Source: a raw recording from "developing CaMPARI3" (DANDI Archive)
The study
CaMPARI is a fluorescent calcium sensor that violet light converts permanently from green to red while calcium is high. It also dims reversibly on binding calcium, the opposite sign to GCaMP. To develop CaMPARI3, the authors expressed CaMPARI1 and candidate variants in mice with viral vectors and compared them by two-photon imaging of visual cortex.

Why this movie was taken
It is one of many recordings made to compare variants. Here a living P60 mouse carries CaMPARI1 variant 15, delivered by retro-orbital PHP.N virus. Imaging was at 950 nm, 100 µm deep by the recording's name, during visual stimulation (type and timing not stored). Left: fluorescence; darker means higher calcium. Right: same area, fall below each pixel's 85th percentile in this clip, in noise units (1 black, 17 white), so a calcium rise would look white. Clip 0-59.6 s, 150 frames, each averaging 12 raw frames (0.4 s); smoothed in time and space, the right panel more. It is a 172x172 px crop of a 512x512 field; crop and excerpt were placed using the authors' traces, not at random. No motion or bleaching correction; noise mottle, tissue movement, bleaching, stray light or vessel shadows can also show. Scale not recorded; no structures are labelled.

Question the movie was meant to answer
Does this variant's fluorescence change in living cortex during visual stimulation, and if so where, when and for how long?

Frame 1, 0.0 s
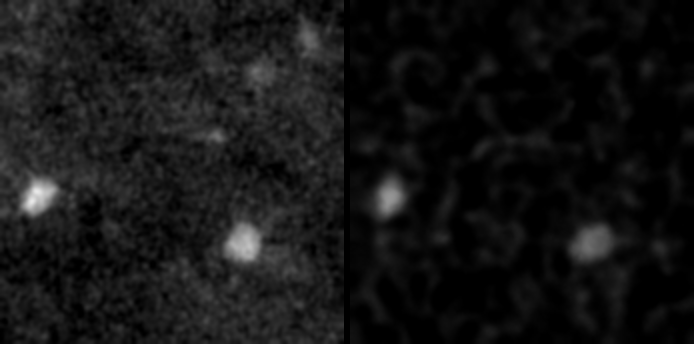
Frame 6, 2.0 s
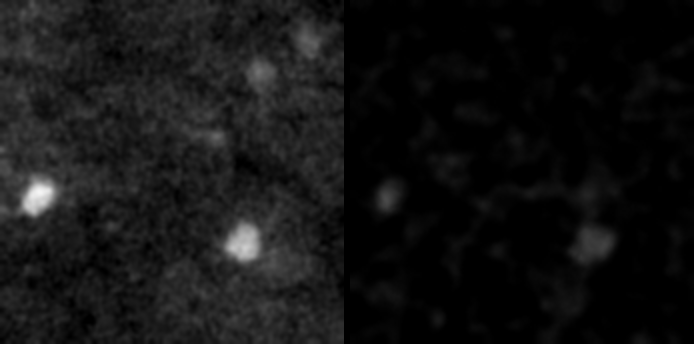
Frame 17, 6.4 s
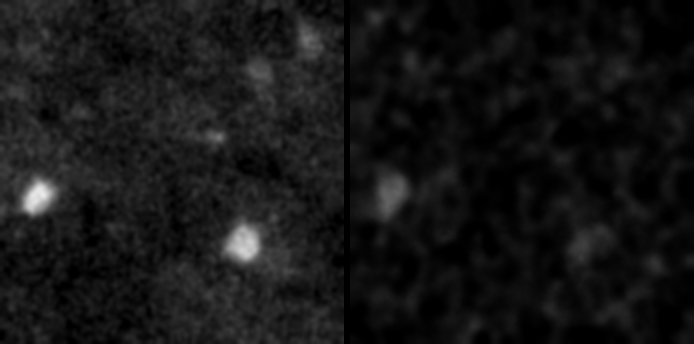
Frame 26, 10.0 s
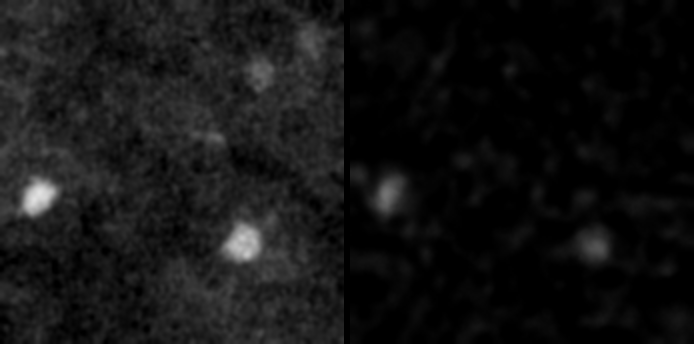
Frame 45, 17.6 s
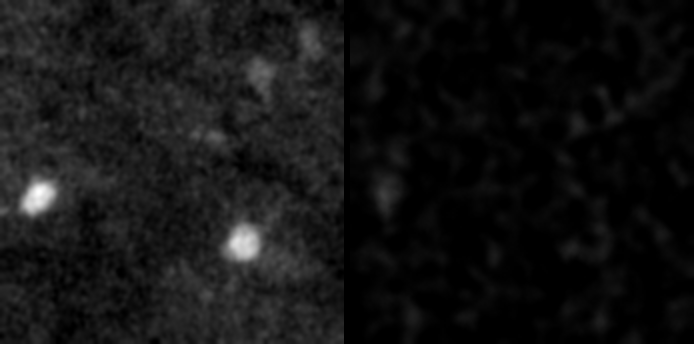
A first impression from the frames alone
The pattern of responses across cycles appears to repeat after four cycles (32 s), which the notes do not point out. Frames and notes: sorted by field-wide onset, the two cells run as follows. Near -2 s (already under way at the start) both are dimmed; 6 s both; 14 s almost none, with a faint narrow left remnant; 22 s mainly right. Then 30 s both; 38 s both; 46 s almost none, with a weak left remnant; 54 s mainly right. Slots five to eight match slots one to four in kind, including the weak left trace at 16.8-17.6 s and 47.6 s, and the nearly deficit-free lulls near 20.4 and 52.4 s. Inference: this could be a fixed sequence of four stimuli, or of eight directions in 45 degree steps seen by orientation-selective cells, where the opposite direction comes four steps later. It would be stronger evidence of visual drive than the 8 s rhythm alone, since a field-wide artefact would not easily carry cell-specific, slot-specific sizes. Cautions: fewer than two full sequences, two selected cells, a post hoc pattern, and sizes that do not match exactly (left leads at 6-10 s, right at 38-44 s; the first episode clears earlier in its cycle than the one at 30 s).

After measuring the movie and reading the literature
Two neurons' stimulus responses seem to repeat; unproven
Two mouse visual-cortex neurons dim in time with an 8-second clock, and their strong and weak responses look alike in the first and second four cycles, but the likeness is within reach of chance and does not appear in the other cells tested.

The test that would decide this, the full 40-slot recording compared at lags 4 and 8 or against a stimulus log, cannot be run on a one-minute clip. The nearest available test is negative: pooling evoked responses of six cells from four movies gives no four-slot repeat (p=0.36), and the four cells outside this movie give p=0.72.

What is seen is narrower. The two bright neurons dim when calcium rises, in 7 of 7 and 6 of 7 complete slots, starting about 4-4.5 s into each 8 s cycle counted from the recording start. Two cells in another animal do the same (7/7 and 6/7), but most ROIs do not: 5 of 12 exceed 3% in at least five of seven slots. Field-wide troughs agree in phase across six movies from five animals (by animal p=0.016), although 8 s is the strongest period in only three of six. A clock tied to the microscope's start points to an external stimulus. Eight grating directions shown five times would fill 320 of the 321 s, and PMC9871923 used such a design at 950 nm. For this recording that is inference; the record is silent.

The pattern the reader described is there in two of two bright cells: roughly strong, strong, weak, intermediate, twice over. Level dimming is 13, 16, 7, 7 then 17, 11, 5, 5% (left) and 14, 14, 5, 12 then 26, 18, 4, 9% (right). Motion, neuropil and background do not explain the sizes. Averaging and smoothing cannot make a 32 s pattern, but choosing the excerpt for its clearest dip favours slot 12, and the percentile baseline makes some left-cell responses (12.0 and 9.4% in "mainly right" slots) look smaller than they are.

The repeat is weak as evidence. Among 105 pairings, the four-apart one gives p=0.057-0.086 for both cells, uncorrected for choosing the pattern after looking. Lag 4 is not uniformly the best lag. Two dim cells in the field are negative. The claim that cell-specific sizes make it strong fails: the cells rise and fall together (r=0.75-0.85) and their difference does not repeat (p=0.18-0.76). Power is only 33% at moderate noise, so the negatives do not exclude tuning either.

Commitment: stimulus-timed drive of these cells, about 90%. For the repeat: ordered directions and orientation tuning about 40%, chance 40%, shared state 17%, artefact 3%. Cause and stimulus order are untested. Orientation-dependent CaMPARI dimming is already published (PMC9871923, PMC6202339); at most the variant and delivery route are new.

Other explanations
1. Chance arrangement of real but variable visual responses, or shuffled stimulus order: about 40%. For: marginal post hoc p-values, pooled p=0.36 and, without this movie, 0.72. Against: lag-4 correlations 0.71-0.93 in both cells, though from 3-4 pairs.

2. Shared slow gain or state change: about 17%. For: left and right correlate 0.75-0.85 across slots and only the shared component nears significance; light anaesthesia in related work. Against: nothing makes a slow state return at exactly four slots; shared orientation preference would also give this correlation.

3. Field-wide artefact setting the somatic slot sizes: about 3%. For: field-wide falls of 0.7-5.3% per slot here, and screen light could add to them. Against: slot order is unchanged with neuropil coefficients 0, 0.7 and 1, drift is 0.05 px or less, and background ROIs reach p<=0.05 in only 2%.

4. Four-stimulus sequence: not separable from the main reading of the repeat, included in its 40%; would fit 40 cycles as 4 x 10.

Processing: 12-frame averaging and 0.4 s smoothing cannot create an 8 s or 32 s pattern (inference). The crop and excerpt were chosen for the clearest dip, which favours large slot-12 responses. The evoked test leaves the slot 8-12 pair out and gives p=0.086. The per-pixel 85th percentile baseline makes responses starting from a high level look small, and so helps create the reader's categories; display clipping affects the left cell.

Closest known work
Nearest: PMC9871923 (opened, passages read). Same: CaMPARI1 dimming in mouse V1 at 950 nm, 8 grating directions for 4 s, 4 or 8 s gray, 5 repeats, tuned and oriented cells by ANOVA. Differs: local AAV injection, CaMPARI1 and 2 rather than variant 15, no four-slot comparison, stimulus order not stated in the passages read.

PMC6202339 (opened, passages read): CaMPARI2 and CaMPARI2-F391W, 8 directions, 4 s grating and 8 s blank, OSI computed. Differs: sensor and blank length.

PMC10570384 (opened, passages read): 4 s grating and 4 s gray with jGCaMP7s at 30 frames/s, 512x512. Differs: sensor.

PMC3779894 and PMC7092962 (not opened): two-photon orientation or stimulus selectivity in mouse visual cortex; leads only.

Left as new: at most this variant and delivery route showing the same kind of response; the repeat itself is not established.

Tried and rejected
Replication in other cells and movies: negative, pooled p=0.36 and 0.72. Left-right difference as cell-specific signature: not repeated. Lag 4 as the uniquely best lag: not so in the evoked measure. Field-wide artefact as source of slot sizes: rejected. Drift: rejected. A universal soma clock: rejected, only 5 of 12 ROIs exceed 3% in at least 5 of 7 slots, and 8 s is the dominant field-wide period in 3 of 6 movies. Undetrended autocorrelation peaked at 14.8, 6.8 and 3.2 s in the other three. Not runnable: lag-4 and lag-8 test on all 40 slots; matching to stimulus logs.

